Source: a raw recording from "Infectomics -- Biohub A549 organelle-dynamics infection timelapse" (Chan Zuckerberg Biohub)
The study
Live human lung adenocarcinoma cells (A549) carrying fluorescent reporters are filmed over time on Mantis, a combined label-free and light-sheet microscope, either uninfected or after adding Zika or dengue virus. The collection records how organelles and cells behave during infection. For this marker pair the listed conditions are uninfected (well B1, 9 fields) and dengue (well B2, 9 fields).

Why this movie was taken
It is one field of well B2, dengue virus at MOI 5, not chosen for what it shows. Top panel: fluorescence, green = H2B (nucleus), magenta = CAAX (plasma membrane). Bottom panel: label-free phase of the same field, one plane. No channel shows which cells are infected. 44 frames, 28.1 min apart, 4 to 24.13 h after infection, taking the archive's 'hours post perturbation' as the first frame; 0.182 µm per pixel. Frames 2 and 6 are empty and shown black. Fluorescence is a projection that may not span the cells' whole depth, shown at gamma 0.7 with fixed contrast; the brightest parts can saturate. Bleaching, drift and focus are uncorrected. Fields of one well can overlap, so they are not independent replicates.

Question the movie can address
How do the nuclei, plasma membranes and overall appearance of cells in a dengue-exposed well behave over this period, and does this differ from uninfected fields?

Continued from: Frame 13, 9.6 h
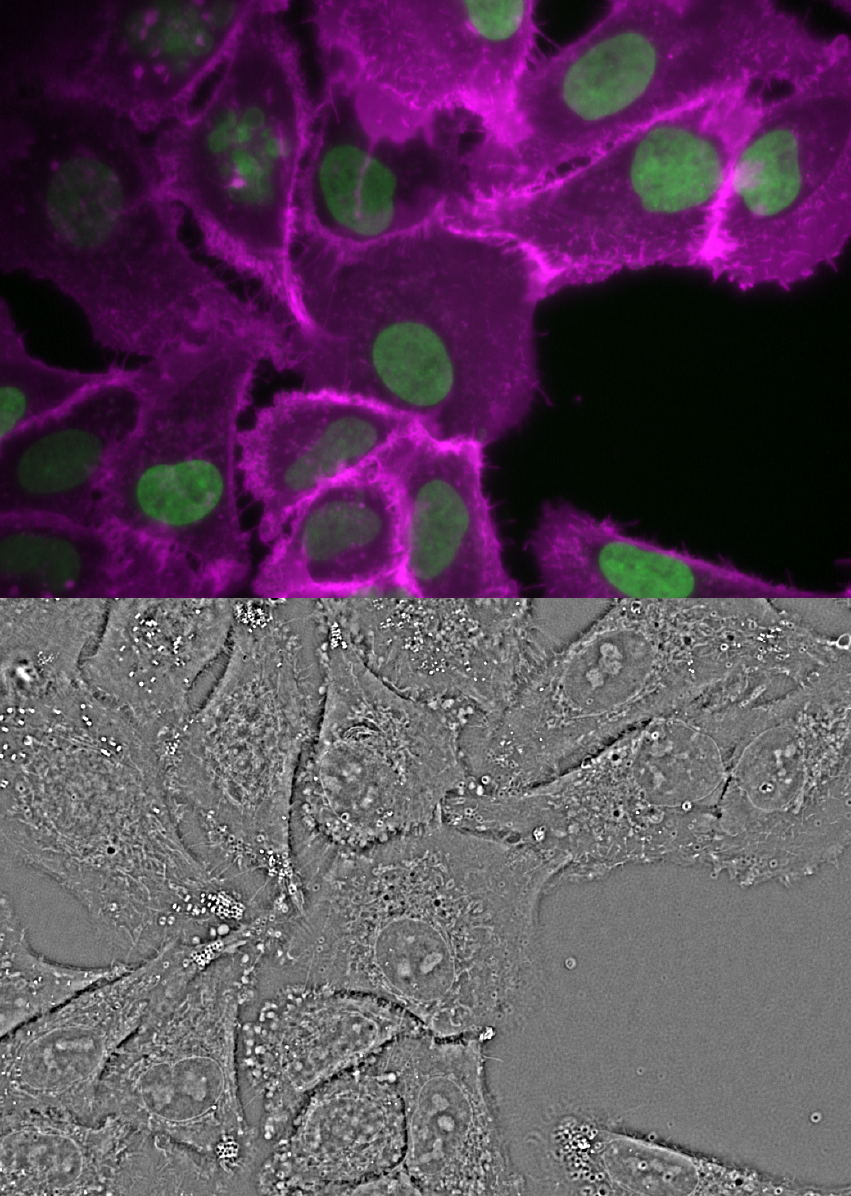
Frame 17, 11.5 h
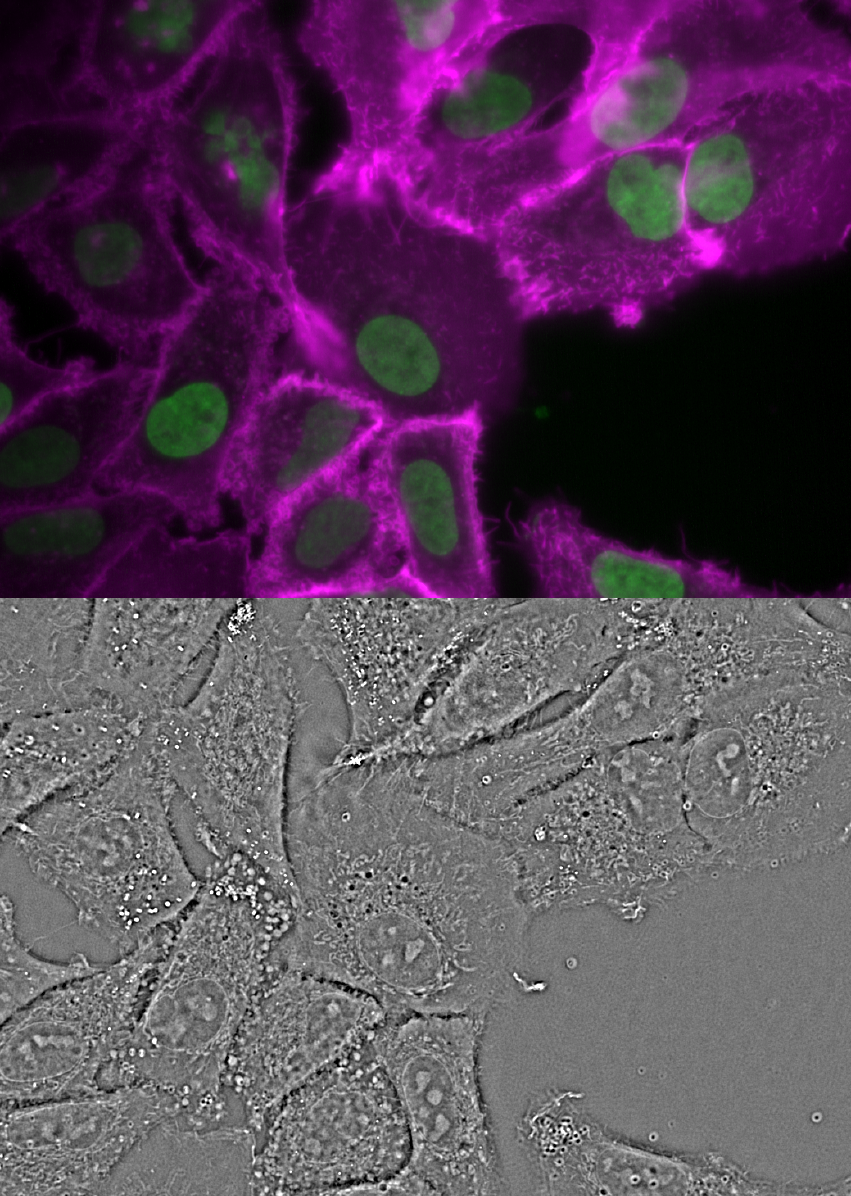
Cells in this field still divide past 10 h. The dim-nucleus cell beside the multilobed pair was flat at 9.6 h, became a round mitotic dome moored by long retraction fibres at 10.1 h, and was replaced by two compact, angular cells at 10.6 h. By 11.5 h both have respread with separate, weakly labelled H2B nuclei. Rounding, chromosome separation and cleavage thus again took under an hour, with no sign of mitotic delay.

The smooth-nucleus cell turns toward the upper-right group and speeds up after 10.6 h, carrying its nucleus well over one nuclear length and squeezing beside or beneath the top cell. Its body elongates and trails a tapered tail, opening space beside the multilobed cell, as front traction and rear contraction would produce.

The left upper-right daughter throws up a ruffle by 10.6 h that soon collapses, while its free margin advances; its nucleus is indented, perhaps by crowding. The multilobed cells remain attached. Dengue RNA replication could be under way by now, but no visible change reports it.

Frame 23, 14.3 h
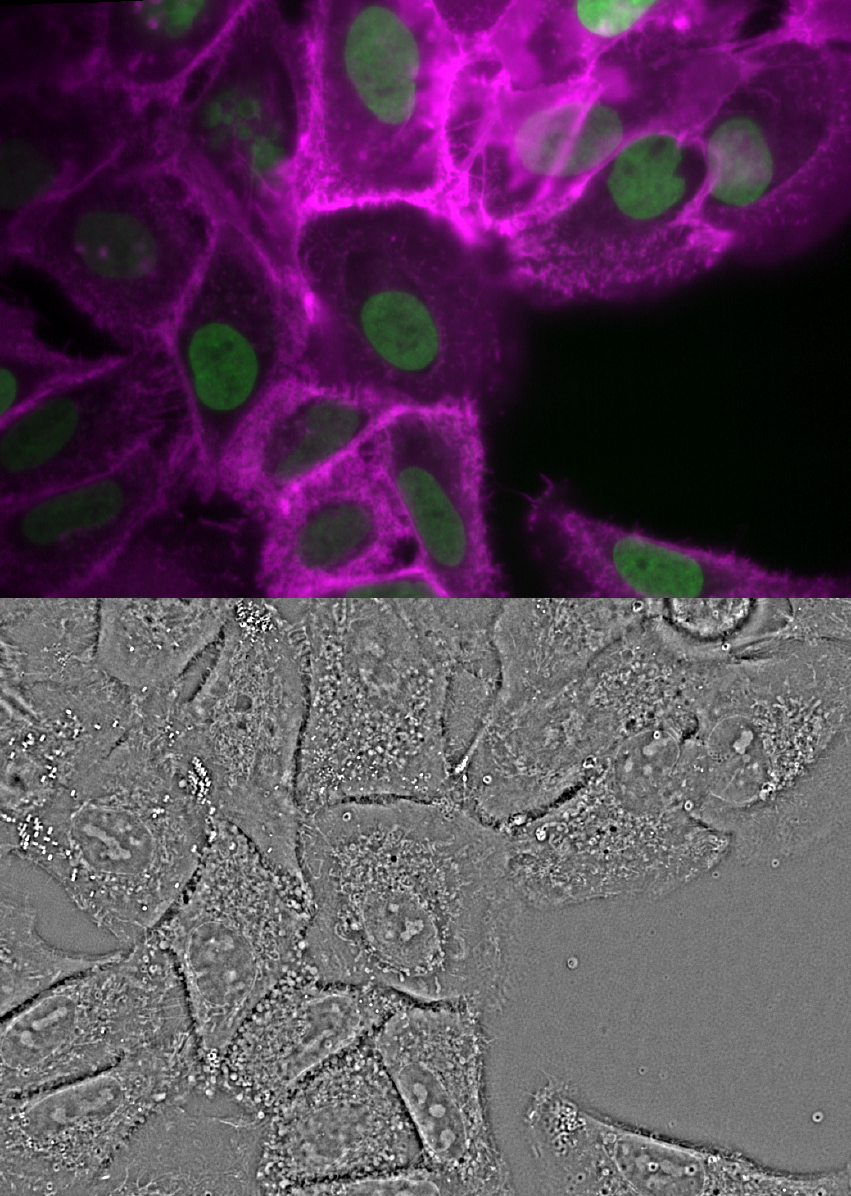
The smooth-nucleus cell finishes its passage through the upper group and runs along the top edge of the field, carrying its dim nucleus roughly 40 µm farther by 13.8 h. At the same place a smooth, rounded dome stands at 14.3 h, so the migrating cell has probably rounded for mitosis. Its chromatin lies out of view, so death is not excluded.

The top cell moves the other way, taking over the space: its nucleus comes fully into view, the gap beside the multilobed cell closes, and its ragged margin settles into a straight, CAAX-rich border against the broad-lamella cell. A protrusion from the upper group extends over that cell around 12.9-13.4 h, then withdraws, suggesting contact limits further advance, perhaps by contact inhibition of locomotion.

The cell to the left of the broad-lamella cell shifts its nucleus about 12 µm up. In the upper-right pair, the straight boundary bows and the left daughter's nucleus becomes deeply notched, probably from crowding. A cell with very bright H2B begins to enter at the top edge.

Motility and adhesion persist, with no clear death or dengue-specific change.

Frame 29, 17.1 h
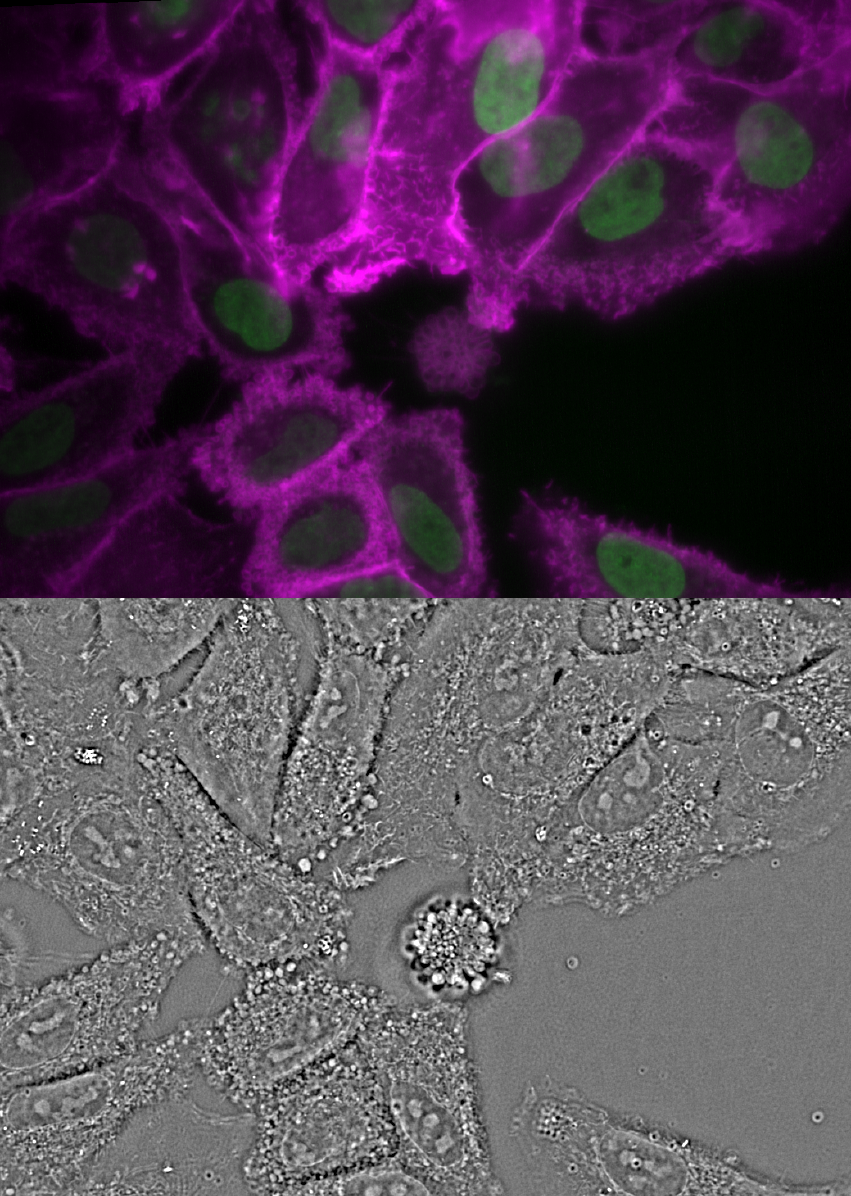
The film now shows its first probable cell death. The broad-lamella cell stayed flat, with a smooth interphase nucleus, until 16.2 h, then collapsed within one interval into a small sphere covered in blebs, joined by fine retraction fibres. By 17.1 h it is still densely blebbed, with no H2B visible. Earlier mitotic domes were mostly smooth and showed some chromosomes, so apoptosis is likely, with actomyosin contraction tearing the cortex from the membrane. A nucleus above the projection and an abnormal mitosis remain possible. Dengue could be responsible, but one death without an infection marker cannot show it.

Two other cells divide. The dome at the top edge, probably the smooth-nucleus cell, had become two adjoining rounded bodies by 14.8 h; they respread, and a weak H2B nucleus is in view by 16.2 h. The top cell's constricted nucleus condensed into clumps, probably prophase, as its margin withdrew at 15.2 h. It rounded by 15.7 h, then a narrower cell with a dimmer nucleus respread; a second nucleus at the field edge is probably its sister. CAAX-rich membrane advanced over the vacated footprint as the cell with the brightest nucleus came down from the top edge, while the cell to the left edged about 11 µm toward the remaining gap, as neighbours commonly do when space opens.

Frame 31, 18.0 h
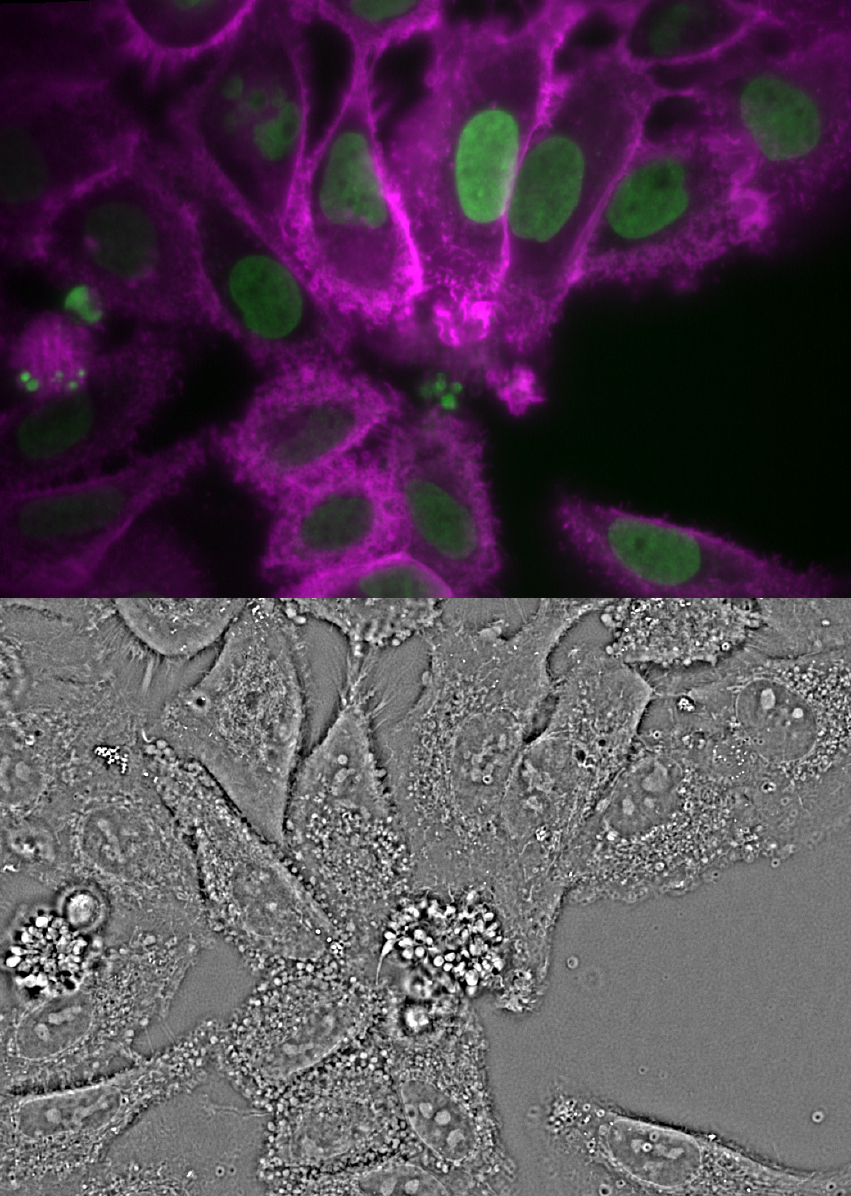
The broad-lamella cell is almost certainly dying by apoptosis. It stayed a blebbed sphere through 17.6 h, shedding a small round body beside it, and by 18.0 h several compact H2B beads lie there among more rounded bodies. That pattern fits chromatin condensation and nuclear fragmentation, which caspases usually drive, and makes the abnormal mitosis considered at 17.1 h unlikely.

A second blebbed cell, at the left field edge by 17.6 h, is fully in view by 18.0 h with its own H2B beads and a round, H2B-rich body. It probably died outside the field and drifted in over still-attached cells. Two deaths fit a late dengue effect, but cannot establish one.

Neighbours are closing the vacated space. The upper cells' ruffled front pulled back at 17.6 h, then a broad sheet advanced under or around the corpse to near the island. Behind them, contacts loosened: gaps opened around the top daughter cell, which narrowed to a tail with taut fibres. The multilobed cell remains attached.

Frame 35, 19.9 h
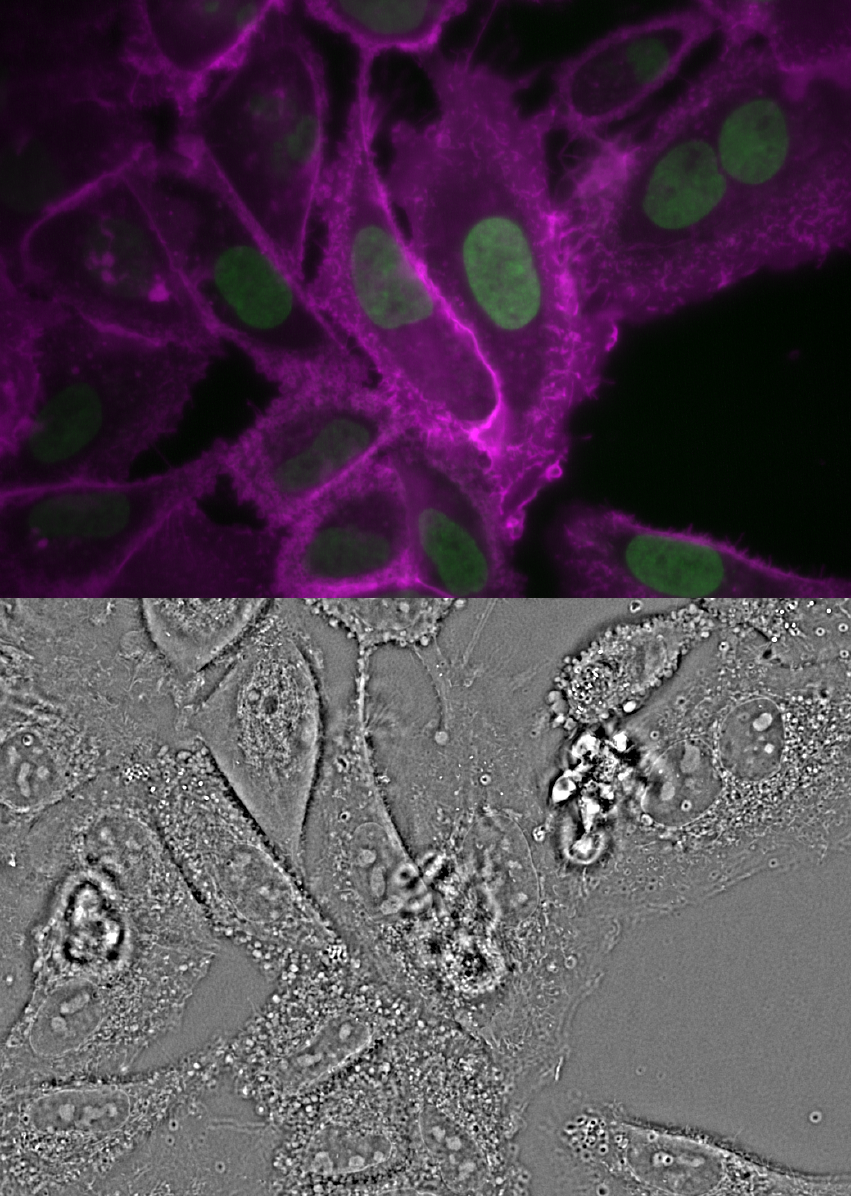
A third cell dies, again most likely by apoptosis. The cell to the right of the brightest nucleus was flat, with a smooth nucleus, at 18.0 h. By 18.5 h it had shrunk to a blebbed remnant with an irregular, compacted H2B mass, and by 19.0 h it was a densely blebbed sphere with only hazy H2B. Three deaths in a few hours fit the hypothesis of late dengue cytotoxicity, but still need uninfected fields for comparison.

Neighbours seal both vacated spaces. The bright-nucleus cell, which came down from the top edge, and the top daughter both move toward the island, each nucleus travelling nearly 20 µm. The bright-nucleus cell's CAAX-rich ruffle, prominent at 18.5-19.0 h, gives way to a flatter sheet that reaches the island; its flank meets the right-hand cells by about 19.4 h.

The first corpse now overlies these cells, probably carried on their surface; partial engulfment is possible. The older corpses lose their dense blebs and become coarser bodies, as in late apoptosis. The right-hand pair's nuclei draw together, with no clear membrane between them, so overlap is likelier than proven fusion.

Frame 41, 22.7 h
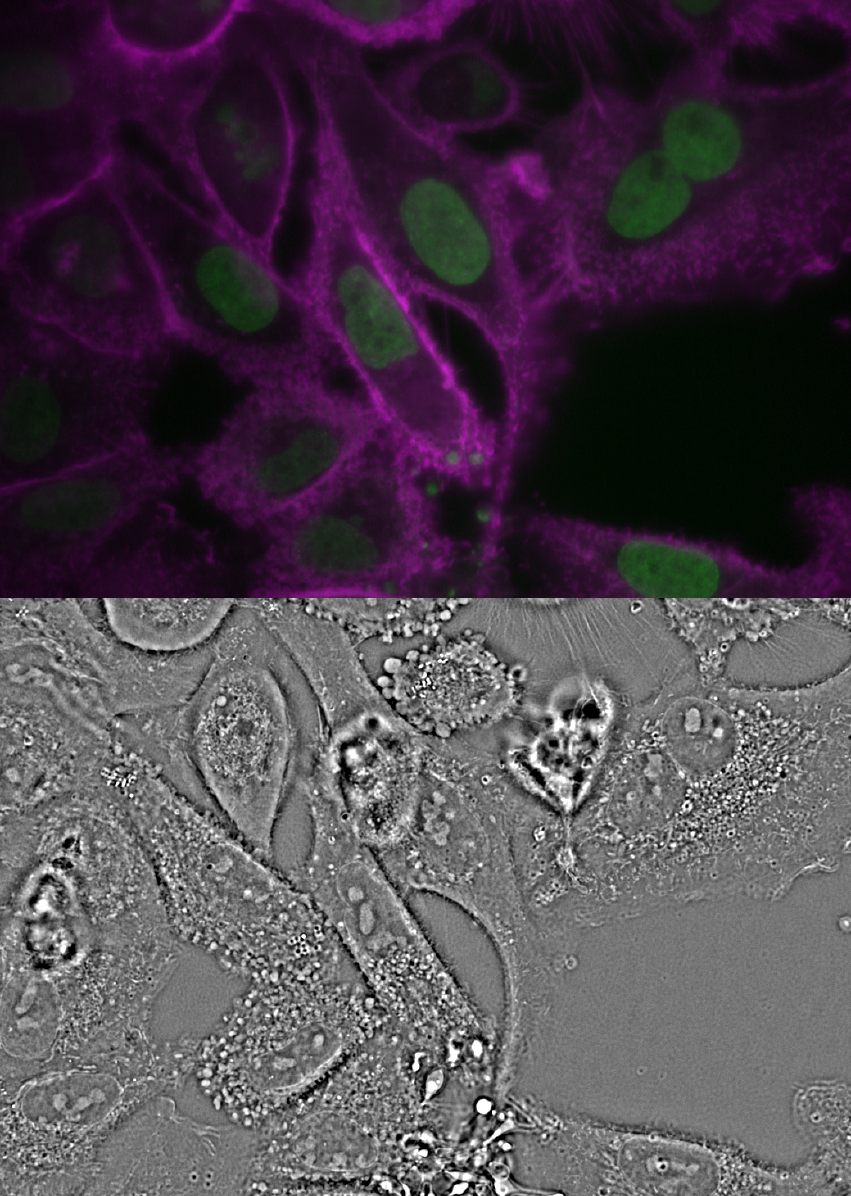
A fourth cell dies, very probably by apoptosis. The right-hand cell of the lower island pair was flat with a smooth nucleus at 20.4 h. By 20.9 h it was a blebbed mass with broken H2B, and its H2B beads had scattered by 22.3 h. Some beads later overlie the top daughter's tip; whether it engulfs them is unclear. Four deaths strengthen a late cytotoxic trend, but don't identify dengue as the cause.

Division has probably not stopped. A cell at the top edge, spread with its nucleus in view at 22.3 h, has withdrawn by 22.7 h and left long, radial CAAX-rich fibres over its footprint, as earlier mitotic cells did. Its chromosomes lie out of view.

This time the bright-nucleus cell retreats instead of filling the space. Its nucleus moves about 10 µm away from the island, and from 21.8 h it peels from the top daughter. Fine fibres briefly bridge the gap before its edge becomes a taut arc, as lost adhesion under actomyosin tension would produce. The first corpse travels with it, supporting attachment or partial engulfment.

The small cell beside the third corpse shifts by nearly 30 µm, parting from it only at the end, and rounds up. Its knobbly rim and dim H2B could mean early death, mitotic rounding or simple retraction.

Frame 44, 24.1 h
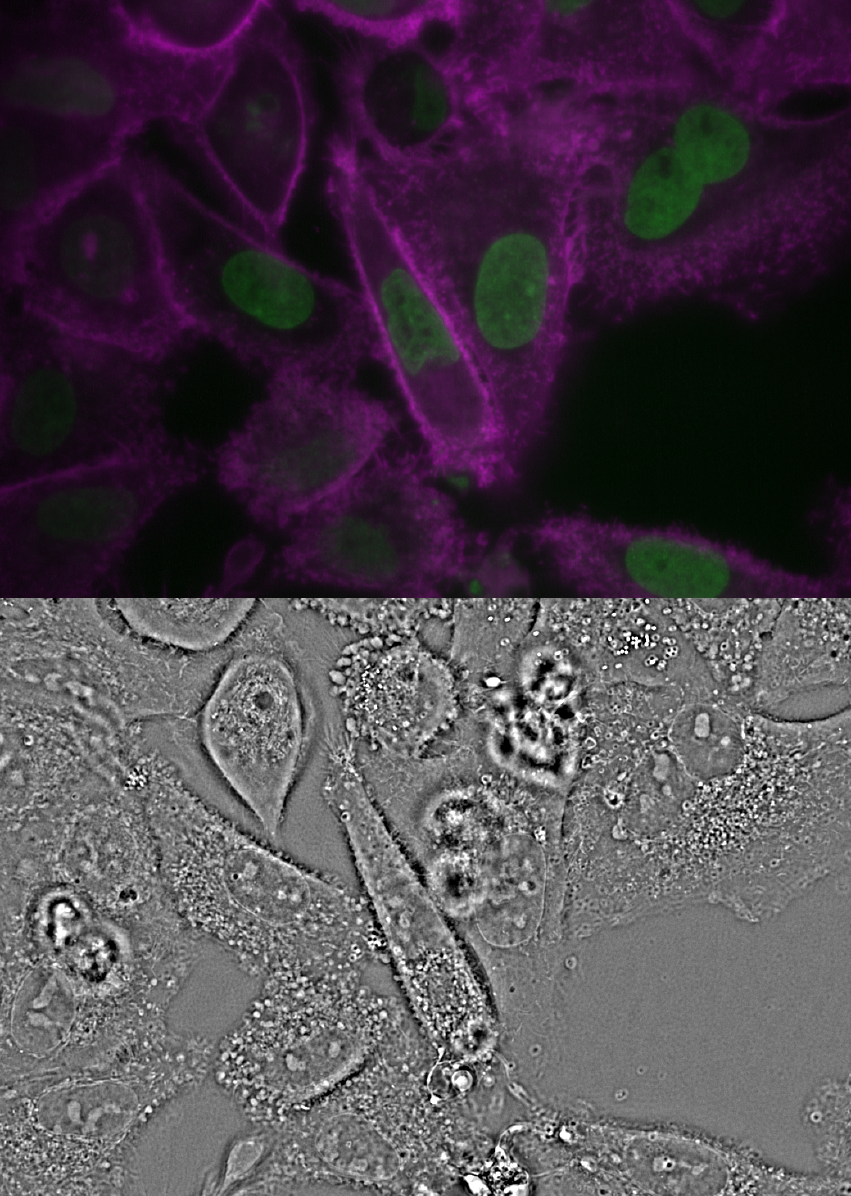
The bright-nucleus cell reverses its retreat and rejoins the top daughter, so their separation was temporary. Its nucleus travels about 16 µm back toward the island and open space, while the taut, arched edge advances; the gap narrows by 23.7 h and is closed by 24.1 h. Its extension behind the daughter withdraws, leaving that cell's rear end free and fringed. Renewed front protrusion with rear release probably drives the turn. The first corpse again travels with the nucleus, so it is firmly attached or partly engulfed.

At the daughter's tip, the H2B beads now cluster just beyond its membrane, which weakens the case for their engulfment. Its nucleus has become narrower and notched, probably squeezed as the cell elongates.

The cell that withdrew at the top edge has returned: a CAAX-rimmed body with hazy H2B at 23.2 h becomes a flat sheet with a compact nucleus by 23.7 h. Rounding and respreading within about an hour favours a completed mitosis, although a sister cannot be identified.

The small cell partly respreads around 23.2-23.7 h, then rounds again. Its H2B shows neither fragments nor a chromosome plate, favouring unstable adhesion over death or mitosis.

No new death is clear. Survivors still move and make contacts at 24 h; whether the four deaths reflect dengue requires the uninfected fields.

